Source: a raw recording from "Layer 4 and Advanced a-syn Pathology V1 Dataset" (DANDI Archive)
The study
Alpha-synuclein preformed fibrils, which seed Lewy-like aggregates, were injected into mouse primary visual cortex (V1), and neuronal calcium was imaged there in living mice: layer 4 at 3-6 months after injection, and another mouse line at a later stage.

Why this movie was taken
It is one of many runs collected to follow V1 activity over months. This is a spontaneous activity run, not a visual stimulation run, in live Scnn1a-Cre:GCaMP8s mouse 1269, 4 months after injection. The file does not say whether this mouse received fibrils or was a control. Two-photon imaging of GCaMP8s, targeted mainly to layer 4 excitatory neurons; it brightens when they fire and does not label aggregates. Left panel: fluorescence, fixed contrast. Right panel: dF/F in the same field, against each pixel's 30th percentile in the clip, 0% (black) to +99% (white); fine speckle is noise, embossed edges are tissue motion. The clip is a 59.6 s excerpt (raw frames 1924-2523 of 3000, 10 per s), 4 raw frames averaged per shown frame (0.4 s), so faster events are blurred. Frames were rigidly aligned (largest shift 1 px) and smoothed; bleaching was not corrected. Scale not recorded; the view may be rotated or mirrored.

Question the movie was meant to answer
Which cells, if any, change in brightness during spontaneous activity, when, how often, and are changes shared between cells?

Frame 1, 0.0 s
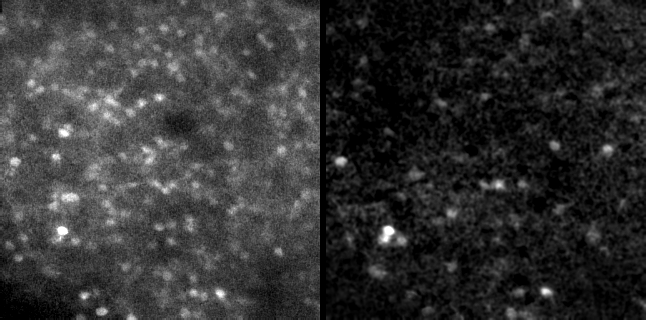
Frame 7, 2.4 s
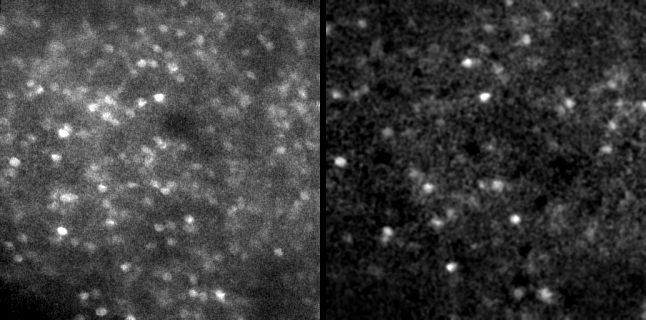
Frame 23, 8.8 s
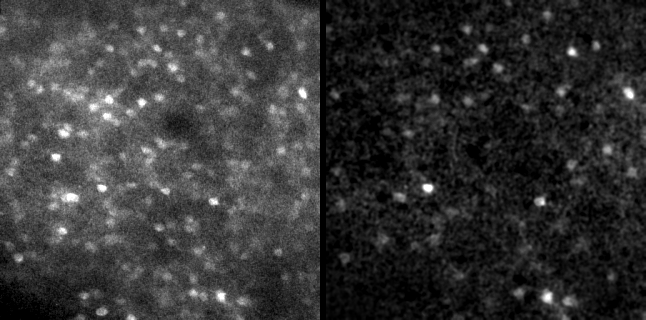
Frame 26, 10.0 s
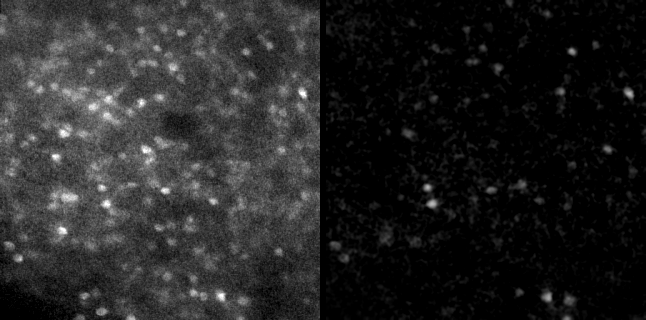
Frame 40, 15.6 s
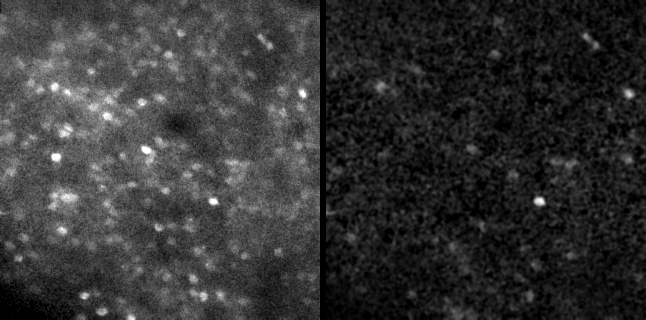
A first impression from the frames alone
Three neurons that fire repeatedly later start the clip as soma-sized holes below their own baseline while many others are raised. Seen: compact dark holes in dF/F at 0-8.4 s (clearest 3.2-6.8 s) sit where three somata later become repeatedly or persistently bright. The mid-field hole is still visible at 6.8 s and that cell flashes at 8.8 s; the other two holes are still visible at 8.4 s. The notes counted about 15 cells that brightened late but did not link them to the cells that dominate later. Inference: these cells may be suppressed during the broad spell and then released, for example through local inhibition, giving two opposed ensembles. Plain alternatives: the focal plane moved and brought them into view, or their 30th-percentile baseline is high because they are raised for most of the clip, so true rest looks negative. The holes would be hidden by the dark background at 10.0 s, so their exact end is uncertain.

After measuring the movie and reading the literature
Dark holes are mostly quiet cells, not suppression
For about the first eight seconds some nerve cells look like dark holes while their neighbours glow, but their measured brightness is close to the lowest they show later, so they are more likely quiet cells judged against a baseline set by their own later activity than cells being actively silenced.

What cannot be shown comes first. True rest was never observed, behaviour is unknown and the spell happens once, so suppression is not excluded. When later frames are matched for neuropil, two of the three cells are 24% dimmer early and the third 9% dimmer.

In the first eight seconds many layer 4 neurons are bright together, with soma-sized black holes among them. The holes are real in the right panel: the three mapped cells read about 0-1 grey level against 14-34 around them, and 22 spots pass one threshold. The cells do become busy later: the one beside the dark patch is raised for most of 11-60 s, the mid-field cell jumps at 8.4-8.8 s, another at 18.8 s.

Were they pushed below rest? Early levels are 238, 155 and 180 units; lowest later levels 222, 165 and 162; the baselines used for display about 305, 187 and 199, high because these cells are active for most of the clip. Quiet therefore plots as negative, is clipped to black, and shows against a background raised about 15%. The display (percentile baseline, clipping at zero, a one-minute excerpt) can thus produce the holes from quiet cells.

Of 253 cells, 3 are unusually low in raw traces, within chance. Later troughs partly fall in brief field-wide dimmings; with these removed the count is 7, at the edge of chance (1-7), and the three cells are within 4% of their lowest later values. Other corrections disagree: full neuropil subtraction gives 24, dividing out all common brightness gives 45, both above chance. These assume that the slow rise spreads into every soma; FISSA states that subtraction can create negative signals. The raw test is also weak: a 10% dip injected in every cell flags only 18 of 253.

Release from inhibition is not supported by timing. Hole cells fire no sooner after the spell than from other quiet moments (5.2 against 2.4 s), onsets scatter from 8.4 to 54 s in 23 of 24 cells, and later group activity is not reliably opposed (r = -0.18, within chance), although pairwise correlation is slightly below chance. Soma shapes and registration argue against a focus shift, but texture does differ early.

None of five other movies shows the clear pattern; two show partial parallels after full subtraction. The nearest biology opened is Dipoppa 2018, where running lowers baseline activity in about half of V1 pyramidal cells. Injection group is unknown, so nothing bears on synuclein. I file this as mainly a display and baseline effect on quiet neurons; quietness is inferred.

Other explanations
(1) Active suppression, or cells of opposite behavioural-state preference, about 17%. For: low-cell excess of 12-24 at neuropil weight 0.7-1.0 and 45 after dividing out common brightness, the matched deficits of 24, 24 and 9%, slightly negative pairwise correlation. Against: within chance in raw and fast-dip-corrected traces, no rebound. These corrections assume the slow rise spreads into or scales every soma, which is unproven. The spell level never recurs (later maximum z 0.23 against 1.90), so antagonism is not properly tested.
(2) Axial focus shift, about 7%. For: non-cell texture correlates about 0.85 between early and late blocks against about 0.92 within late blocks, and low-variance pixels change near frame 21; out-of-focus activity could do both. Against: residual lateral shift is sub-pixel with no step, soma and vessel shapes look the same by eye, sharpness changes little (5.93, 6.08, 5.52, 5.96), onsets spread over 46 s and spell-cell offsets over 4.8-11.2 s. No z-stack.
(3) Neuropil over-subtraction in my own traces: a likely contributor, since the low count falls from 24 to 3 without it.
(4) Bleaching or display clipping, about 3%. Bleaching would raise, not lower, early levels. The left display clips bright peaks (35% of later frames of the dark-patch cell), not the early levels.

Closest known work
Nearest for the measurement: PMC5823956 (FISSA; passages opened). Same: subtracting neuropil can make traces negative when it exceeds the somatic signal. Differs: a method paper, not about percentile baselines.
Nearest for the biology: PMC5946730 (Dipoppa 2018; passages opened). Same: running lowered baseline activity in about half of V1 pyramidal and Pvalb neurons, with weak, diverse pyramidal effects. Differs: behaviour measured, passages mostly on layer 2/3, no synuclein.
PMC5030095 (Pakan 2016; passages opened). Same: in darkness 10% of excitatory neurons decreased during running, 28% were locomotion responsive; layer 4 resembled 2/3. Differs: bout averages, no synuclein.
PMC13333928 (passages opened). Same: two alternating neuron groups. Differs: isoflurane burst suppression.
PMC8643497 (passages opened). Same: fibril-seeded mice, awake two-photon imaging. Differs: somatosensory layer 2/3, more activity and synchrony; no suppressed group in the passages read.
PMC8376248 (passages opened). Same: spontaneous V1 ensembles. Differs: stability over weeks.
PMC10774145 (not opened; abstract). Same: ensemble activation suppresses cells beyond 30 µm. Differs: optogenetic.
Left as new: nothing established.

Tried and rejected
Axial shift (texture, sub-pixel registration, soma images): not supported, not closed without a z-stack. Rebound (waiting times): not found. Later antagonism: group correlation within chance, a tiny pairwise effect remains. Field-wide fast dips lowering later troughs: they do; removing them leaves the low count at the edge of chance (7, null 1-7). ROIs over 10% below their own baseline while local neuropil is raised: 4, 2 and 1 in the first three 10-frame blocks, none later; this stricter count captures few of the holes. Same cells in another run: field differs.

